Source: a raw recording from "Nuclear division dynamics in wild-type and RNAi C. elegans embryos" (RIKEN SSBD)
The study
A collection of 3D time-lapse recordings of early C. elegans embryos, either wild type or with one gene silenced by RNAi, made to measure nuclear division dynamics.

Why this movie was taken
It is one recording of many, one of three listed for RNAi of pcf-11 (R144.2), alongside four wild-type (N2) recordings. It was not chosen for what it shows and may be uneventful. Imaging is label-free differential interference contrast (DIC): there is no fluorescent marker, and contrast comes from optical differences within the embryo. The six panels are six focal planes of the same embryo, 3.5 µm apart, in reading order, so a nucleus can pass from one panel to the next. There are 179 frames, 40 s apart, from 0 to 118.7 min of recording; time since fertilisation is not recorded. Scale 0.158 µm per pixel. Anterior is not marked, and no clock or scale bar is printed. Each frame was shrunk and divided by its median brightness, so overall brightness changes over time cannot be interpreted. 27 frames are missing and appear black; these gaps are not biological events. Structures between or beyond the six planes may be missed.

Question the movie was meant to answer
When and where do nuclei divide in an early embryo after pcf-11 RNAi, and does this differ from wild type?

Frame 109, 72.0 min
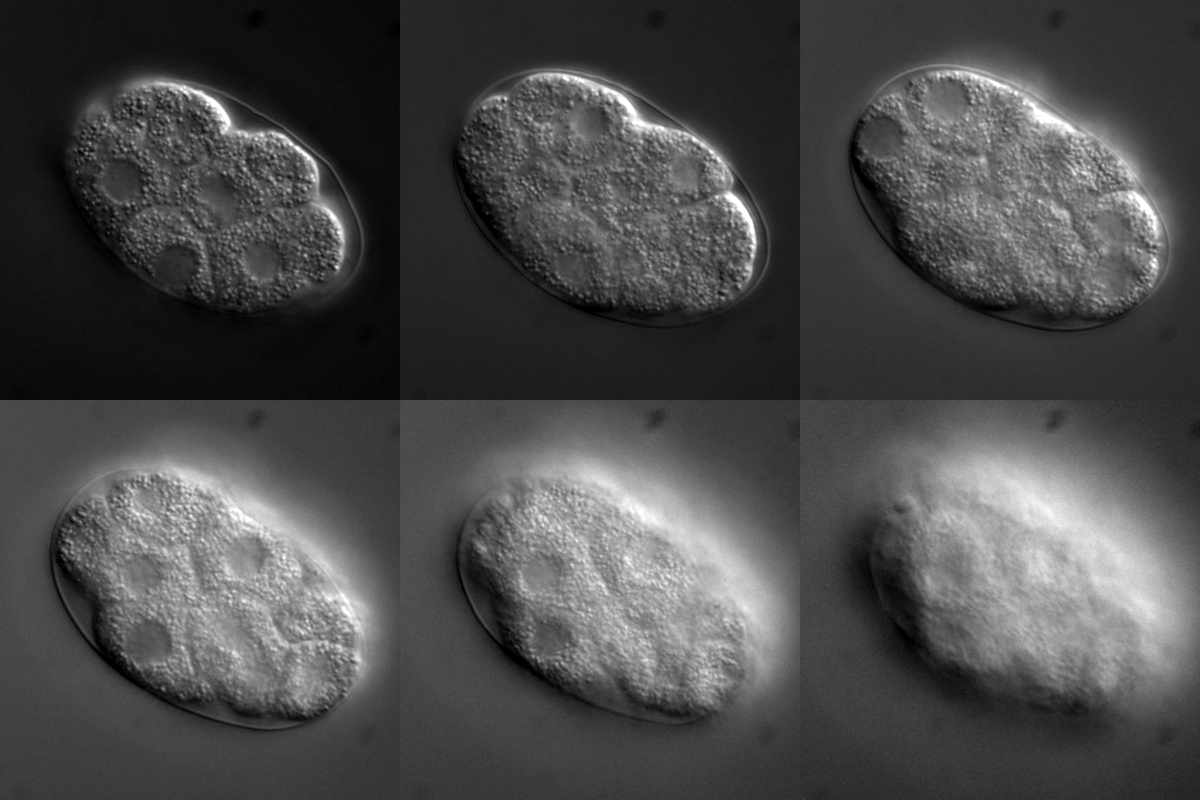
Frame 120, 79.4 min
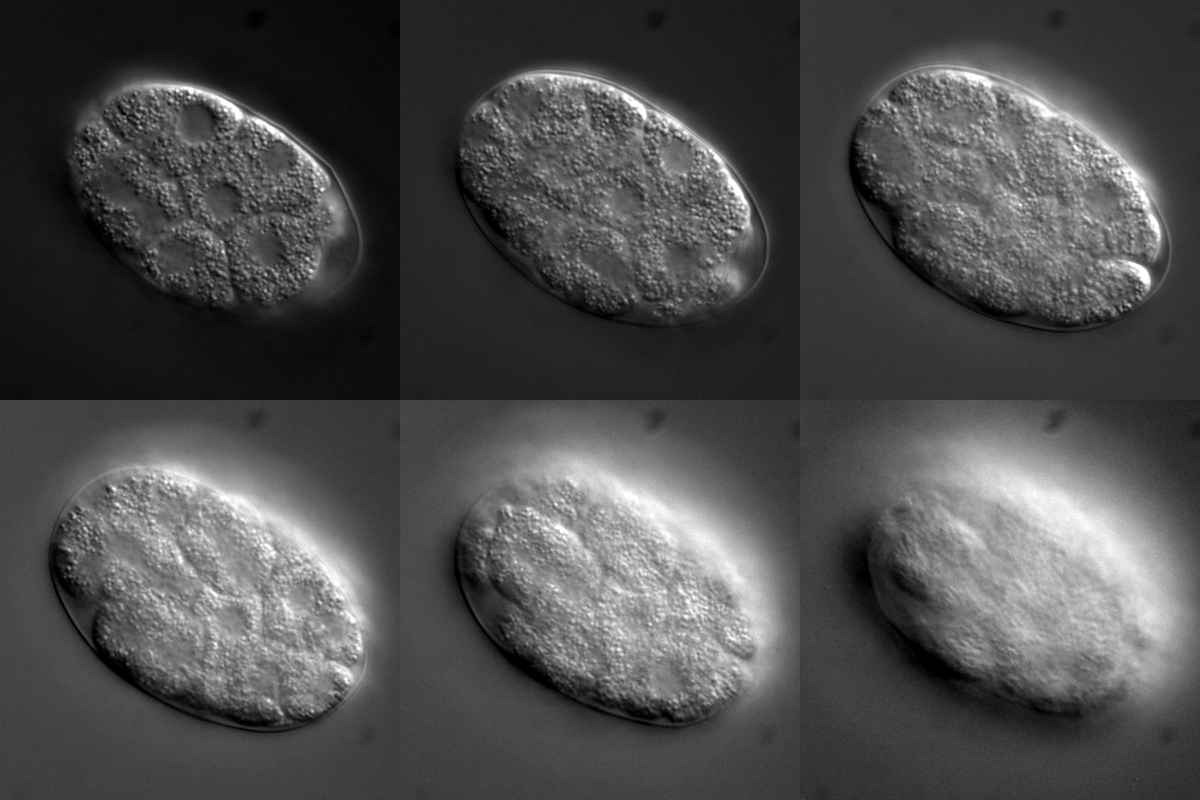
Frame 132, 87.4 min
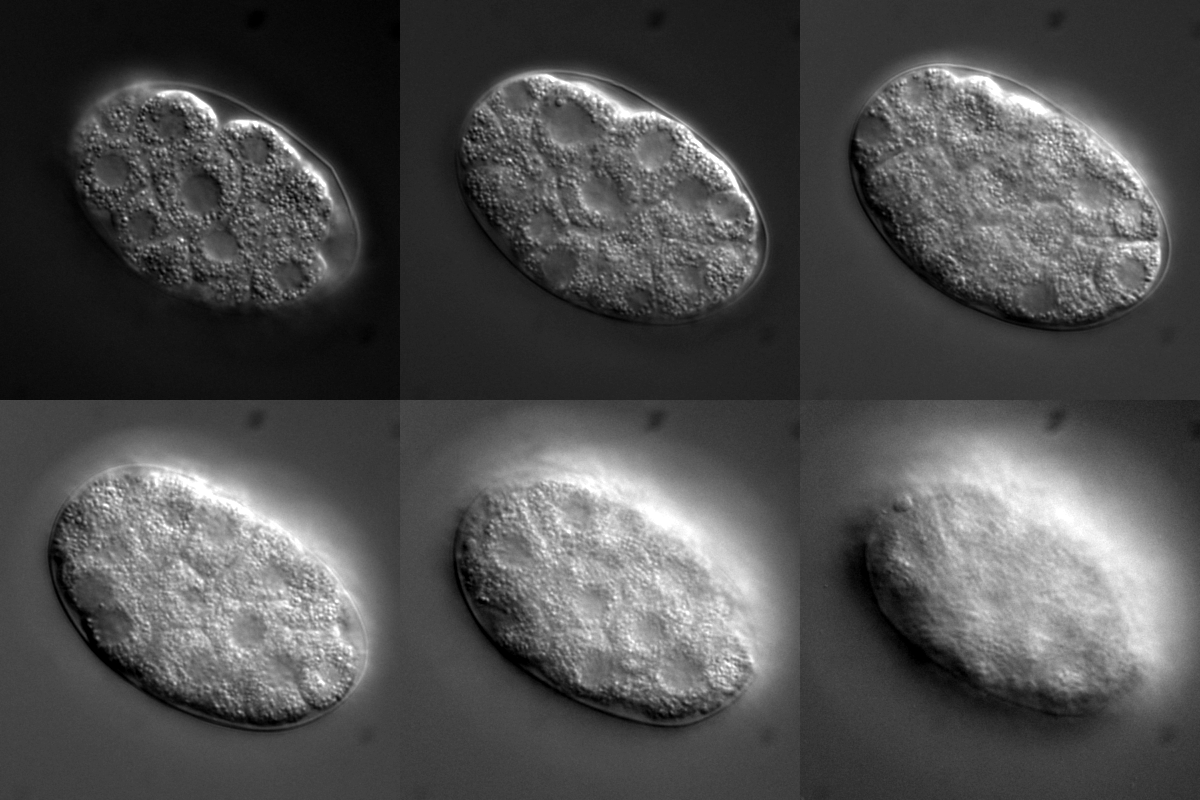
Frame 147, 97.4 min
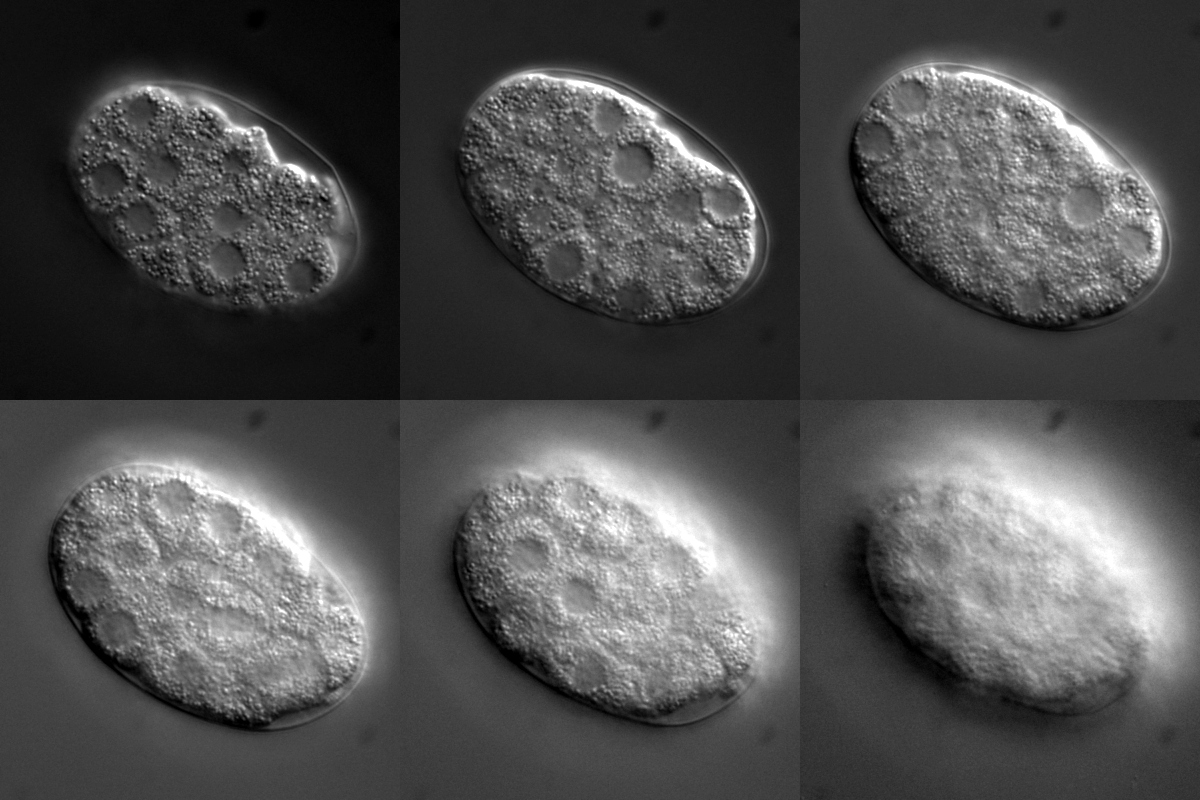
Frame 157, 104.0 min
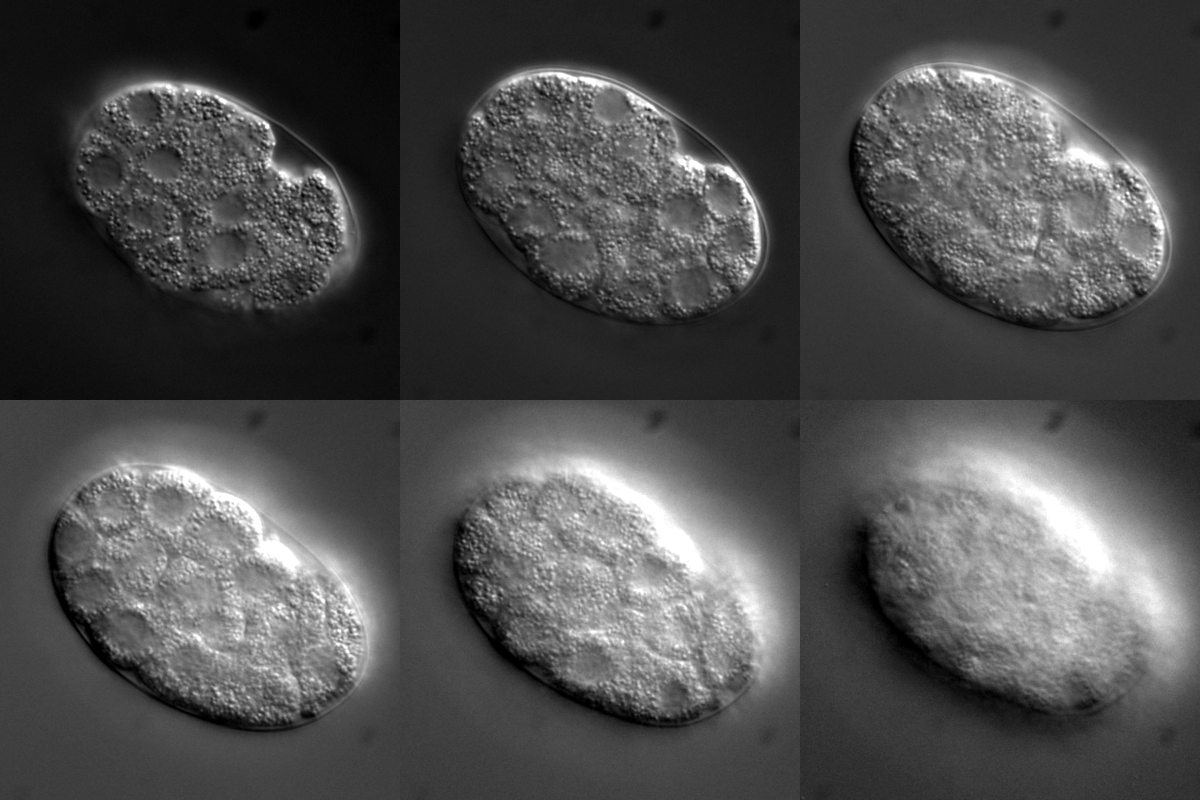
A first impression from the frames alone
Ea appears to enter mitosis about 6 min before its sister Ep, shortening only one of the two E-daughter delays. Seen: E furrows at about 69.4 min. The presumed Ea nucleus is smooth to 102.0 min, pale and elongated at 102.7 min and gone by 104.0 min. Ep's stays crisp to 108.7 min and blurs by 110.0 min. Established: the long E-daughter cycle (42 ± 2 min, PMC4152275) needs embryonic transcription of wee-1.1. Inference: pcf-11 RNAi may have weakened the delay unevenly. The sister comparison is the stronger measure because temperature and frame interval are shared. The absolute shortening is less secure: E furrow to nuclear loss is not a full division-to-division interval, so a few minutes should be added before comparing with published cycles. On that basis Ep is near normal and Ea only modestly short.

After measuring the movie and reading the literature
Gut-precursor sisters' staggered division also occurs in wild type
In one pcf-11 RNAi worm embryo the front gut-precursor cell enters division about 5-7 minutes before its rear sister, but both untreated embryos that could be scored show the same order, one with a gap at least as long, so the stagger is no evidence of an RNAi effect.

The worm's gut descends from one cell, E. Its daughters, Ea and Ep, pause for an unusually long cycle while moving inside. The first reader proposed that pcf-11 RNAi shortened the pause unevenly, because Ea lost its nucleus about 6 min before Ep.

What could not be tested comes first. The two other pcf-11 recordings and two of the four wild types were not scored, cell names rest on position and division history, and no transcript was measured.

The event itself is there, in one embryo. Followed from E's furrow (frame 105), Ea's nucleus is smooth through f154 and gone at f157; Ep's lasts to about f164 and is gone at f166. A texture score puts the gap at 7-10 frames, 4.7-6.7 min, whichever cut-off is used.

The interpretation fails its own control. Ea precedes Ep in both wild-type embryos scored. In wt_N2_030116_02 the gap is about 10-13 frames, at least as long as in the RNAi embryo. In wt_N2_070111_02 the order is the same and, by eye, the gap is about 7 frames. That second number is soft: the score fades slowly, giving 2 to 9 frames depending on the cut-off, and a background searched in the same way reaches similar values. So the shared order is the firm part; equality of the gap is shown in one of two.

The imaging could mislead here. Planes are 3.5 µm apart, nuclei move between them, and missing frames blur timing by a frame or two. Adjacent planes were searched and the tracks are continuous, so a nucleus merely leaving focus is unlikely in the main movie. Median scaling should not affect a ratio of local textures.

A weaker, different possibility remains. From E's furrow to nuclear loss, Ea and Ep take about 34-35 and 39-41 min here, against about 39-42 and 43-48 min in the two wild types scored alike. The MS-daughter cycle is not shorter here (about 22 min, against about 20 min in one N2), so general speed is an unlikely cause. PMC4152275 reports a similar direction of change after loss of wee-1.1. With one RNAi embryo and unrecorded temperatures, this is a lead, not a finding, and the cause is untested.

The record contains no result. I found no printed Ea-Ep gap in the passages read, though lineage plots I could not see may show it. The next step is to score Ea, Ep and both MS daughters in all three pcf-11 and four N2 recordings.

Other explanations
1) pcf-11 RNAi weakens the delay in Ea only, or more in Ea: about 8%. For: other7's gap could be as short as 2 frames by score. Against: the same order in 2 of 2 N2; the gap in other5 is as long or longer; Ep also looks short in the RNAi embryo.
2) Wrong cells, or a nucleus leaving focus: about 6%. For: label-free imaging, planes 3.5 µm apart, inferred names. Against: continuous tracks, adjacent-plane search, Ep followed by the linker.
3) For the secondary point only, temperature or general speed: about 25%. For: temperature not recorded; one N2 movie is from another year by file name. Against: earlier cycles look no faster here (rough AB-to-E about 62 frames, against about 50 in other5; 2MS cycle about 22 against about 20 min).
4) For the secondary point, embryo-to-embryo variation: not excluded with 1 RNAi embryo and 2 N2.

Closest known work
PMC4152275 (opened in passages): wild-type 2E cycle 42 ± 2 min, 2E division about 19 min after 2MS; wee-1.1(ok418) 32 ± 2 and 10 min. Same: the long E-daughter cycle and its shortening when wee-1.1 is lost. Differs: a mutant, not pcf-11 RNAi; Ea and Ep are pooled in the passages read. Its Fig. 4A caption shows lineages of five wild-type embryos, which may display the Ea-Ep gap; I could not see it.
PMC4501849 (opened in passages): screens division asynchrony between sister cells in general; no Ea-Ep value or pcf-11 passage was returned.
PMC4991786 (abstract only): SIG-7 depletion lowers zygotic transcripts; distant.
Left as new: only the unreplicated possibility that pcf-11 RNAi shortens both E daughters' cycles.

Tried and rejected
First reading of other5 took MS for E (its daughters were lost about f112). Corrected from early division order and axis and the long-cycle pair that followed.
The single-point background in a check was replaced by a matched maximum-search background, which weakened the numeric evidence in both N2 movies.
Fixed-plane scoring of other7: last frame at or above 1.8 is f169 for Ea, and f171 for Ep apart from one isolated value at f178; it supports the order but not an exact gap.
In other5 Ep's score rises again at f158 and f163-164 (2.86, 2.89), taken as another nucleus; not checked by picture.
The nucleus linker did not single out the E daughters well enough to score the two other pcf-11 movies.
MS daughters in other7 were not scored. Pictures were refused after a check.

